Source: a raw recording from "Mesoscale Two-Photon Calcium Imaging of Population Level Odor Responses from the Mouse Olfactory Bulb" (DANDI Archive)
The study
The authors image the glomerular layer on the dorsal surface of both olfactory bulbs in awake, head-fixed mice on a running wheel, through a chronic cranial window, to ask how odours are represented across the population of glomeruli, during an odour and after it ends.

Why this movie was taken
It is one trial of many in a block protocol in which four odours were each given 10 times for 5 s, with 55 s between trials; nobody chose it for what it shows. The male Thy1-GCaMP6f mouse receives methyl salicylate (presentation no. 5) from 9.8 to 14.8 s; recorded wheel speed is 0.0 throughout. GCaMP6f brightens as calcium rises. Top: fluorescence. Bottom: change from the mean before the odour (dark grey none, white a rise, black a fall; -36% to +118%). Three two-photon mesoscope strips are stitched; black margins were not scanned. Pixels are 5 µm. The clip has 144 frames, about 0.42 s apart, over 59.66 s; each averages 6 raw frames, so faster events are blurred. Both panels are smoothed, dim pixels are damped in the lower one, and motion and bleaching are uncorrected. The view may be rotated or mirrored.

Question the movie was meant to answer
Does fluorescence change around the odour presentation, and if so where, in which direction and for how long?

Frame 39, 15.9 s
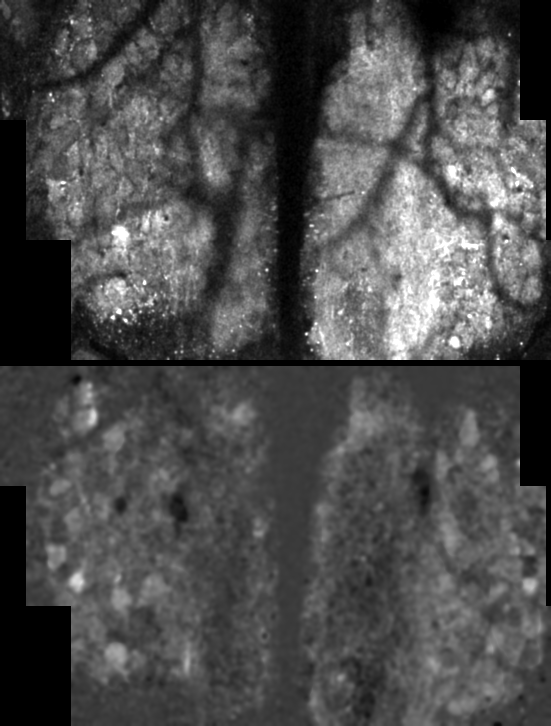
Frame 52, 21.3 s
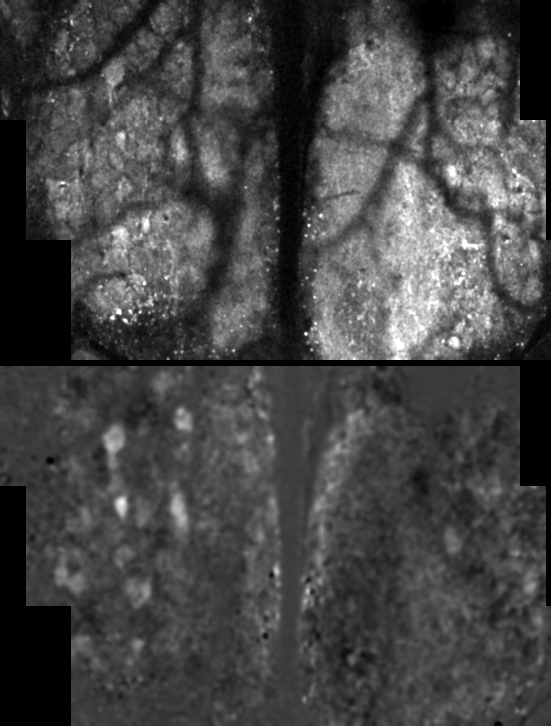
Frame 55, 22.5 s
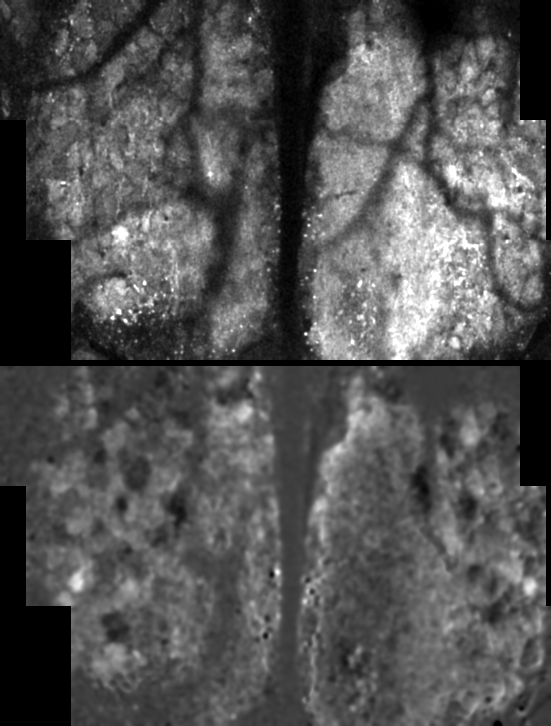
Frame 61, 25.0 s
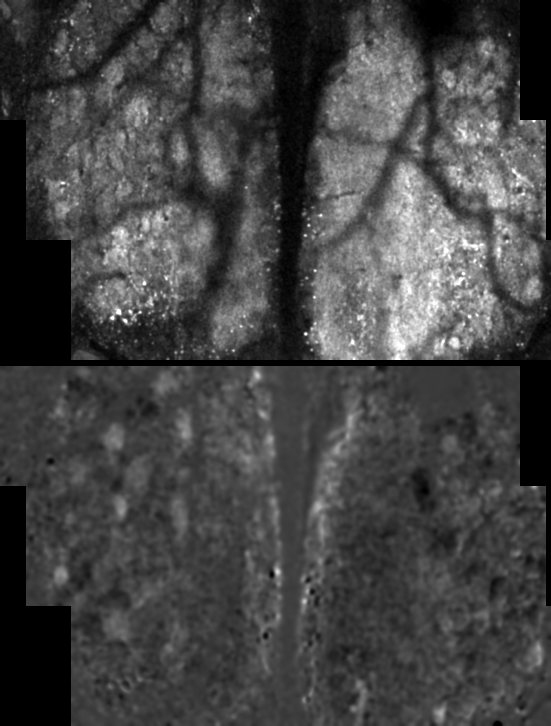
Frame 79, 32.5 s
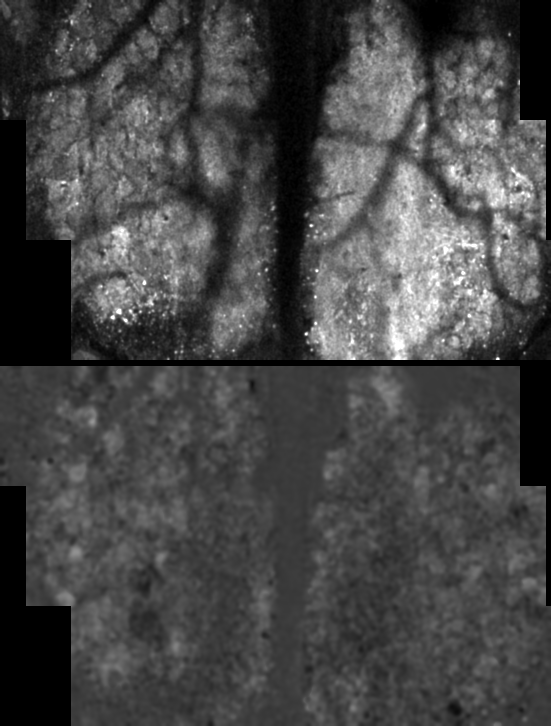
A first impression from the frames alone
One fixed set of glomeruli flashes together several times after the odour, in one bulb only. Seen: at 21.3, 23.8 and more weakly 25.0 s the same four or so separated glomeruli of the dimmer bulb are bright together, and others join at 23.8 s. Between these times, at 22.5 s, the oval and its smaller neighbour are deeply low. These are not the glomeruli methyl salicylate excited most. In the same views the brighter bulb shows no comparable set of discrete bright glomeruli. The notes describe the alternation but not its one-sidedness. Inference: a shared sniff, arousal or movement signal should affect both bulbs, as the other swings in this movie do. A one-sided set suggests unequal nostril airflow, residual odour on one side, or a circuit loop within one bulb. Partners lying out of focus or outside the scanned area in the other bulb remain possible.

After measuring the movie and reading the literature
Repeated flashes after an odour, mostly one bulb
In one trial, about four to ten seconds after an odour ended, the same small group of odour-processing units in one half of a mouse's smell centre lit up together three times, while the units that best matched them in the other half dipped with them but rose much less.

What went against the claim comes first. The event is one trial of one mouse. It did not repeat in either of two other movies of this mouse, nor did the core group's co-fluctuation in one of them. A simple threshold at the three flashes passes as many right-bulb spots (13 of 120) as left (11 of 148), though at least seven right ones lie on the drifting medial rim. The tests that would settle it, one-to-one homologues matched over all odours, the session's other trials, axial motion and airflow in each nostril, could not be run.

What is seen: four left-bulb glomeruli flash together at about 19.5, 21.3 and 23.8 s, with an echo at 25.0 s. Their joint signal reaches 4.8, 6.3 and 4.9 quiet-period SD, against at most 2.2 before the odour and 1.6 late. Three of the four do not respond to the odour itself. Registration leaves the flashes intact. Contrasting flash with in-between frames, 9 left peaks and no right peak exceed 30 points of dF/F, but 10 right peaks exceed 14. Sidedness is therefore a matter of size.

The best quiet-period match of the oval lies beside the forked vessel of the right bulb (r=0.53). It repeats at the mapped place in one of two other sessions. It dips with the oval after the odour and again at 22.5 s, and turns up weakly at two flashes, while the oval rises 3.7-5.5 SD. Across four matched pairs, which share three right places, the right side falls more than 2 residual SD below prediction in 8 of 12 flash measurements; some of this is a general right-side downshift. A glomerulus pair peaking between flashes is equally strong in both bulbs.

I infer shared timing with a left-biased rebound. The cause is untested. Offset sniff bursts are known in awake mice; hidden or out-of-plane right partners remain a strong rival. Residual odour on one side fits poorly.

Processing could contribute. The single plane and vessels can hide right glomeruli; background light differs between the bulbs and changes apparent dF/F; averaging six raw frames blurs the timing; one trial was excerpted, and the contrast frames were picked on the left bulb. None of these readily makes glomerulus-shaped flashes that reverse in 1-2 s.

The source paper (PMC13066794, opened in parts) already reports post-odour ensembles from trial averages. What is left as new is repeated flashing within a trial and its unequal size in the two bulbs; ten literature searches found no such report (37 among them).

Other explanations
1. Optical or matching limit, about 35%: the right match sits in a sliver between large vessels, much of the right medial bulb shows no glomeruli at this plane, and true homologues may be out of plane. Matches are not one-to-one: oval, small neighbour and (184,60) share one right place, (226,32) and (162,20) another, (123,188) and (114,271) a third; (109,78) has no convincing one. Against: the oval's match has similar quiet SD (9-10 vs 10) and its lows are clearly seen.
2. Unilateral circuit rebound or lateralised feedback after shared suppression, about 10%. For: lows precede the rebound; three of four core members do not respond to the odour. Against: no repeat; not separable from airflow here.
3. Residual odour on one side, about 5%. Against: oval, small neighbour and (184,60) are at 0.1, -0.4 and 0.1 SD during the odour.
4. Motion or focus, about 5%. Slow drift is visible after 15 s and axial motion was not measured. Against: glomerulus-shaped flashes reverse within 1-2 s and survive in-plane registration.

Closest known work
Nearest: PMC13066794 (opened, parts): post-odour OFF ensembles in the same dataset. Same: activity after offset in glomeruli not driven by the odour. Differs: trial-averaged, no repeated flashes and no left-right contrast in the passages read. Left as new: three flashes of one set within a single trial, with unequal size in the two bulbs. PMC3610170 (opened, passages): larger, faster sniffs at odour offset and apparent offset responses from sniff bursts in awake mice, which may explain the timing; no left-right contrast in those passages. PMC13179059 (opened, passages): bilateral modulation of glomerular output in Xenopus tadpoles after nerve injury; different species, cause and time scale. PMC5719977 (opened, one Methods passage): window over both bulbs for awake recordings. PMC6933389, PMC7073388, PMC3027679: openings of abstracts only; medial-lateral maps and nasal flow rate.

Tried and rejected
In-plane motion as cause: flashes persist after registration. Chance coincidence: late triplets of the same spacing give at most 3 left members against 11. 'Whole alternation is one-sided': rejected; oval lows and one counter-phase pair are bilateral. 'Right bulb has no upswing at all': rejected; its matched spot rises 1.6-2.6 SD at frames 48 and 59 in plain dF/F. Threshold count as evidence for sidedness: fails (11 left, 13 right). Per-frame counts above 3 SD favour the left at some frames only and include rim motion. The circular-shift test in the main movie gave p=0 for all nine left seeds, so it shows shared fluctuation rather than specific pairing. rec_16120030 frame 42 (19 left vs 7 right) looks bulb-wide in both bulbs and was not counted. Not run: axial motion, one-to-one homologue matching over all odours, other trials of the session, respiration.

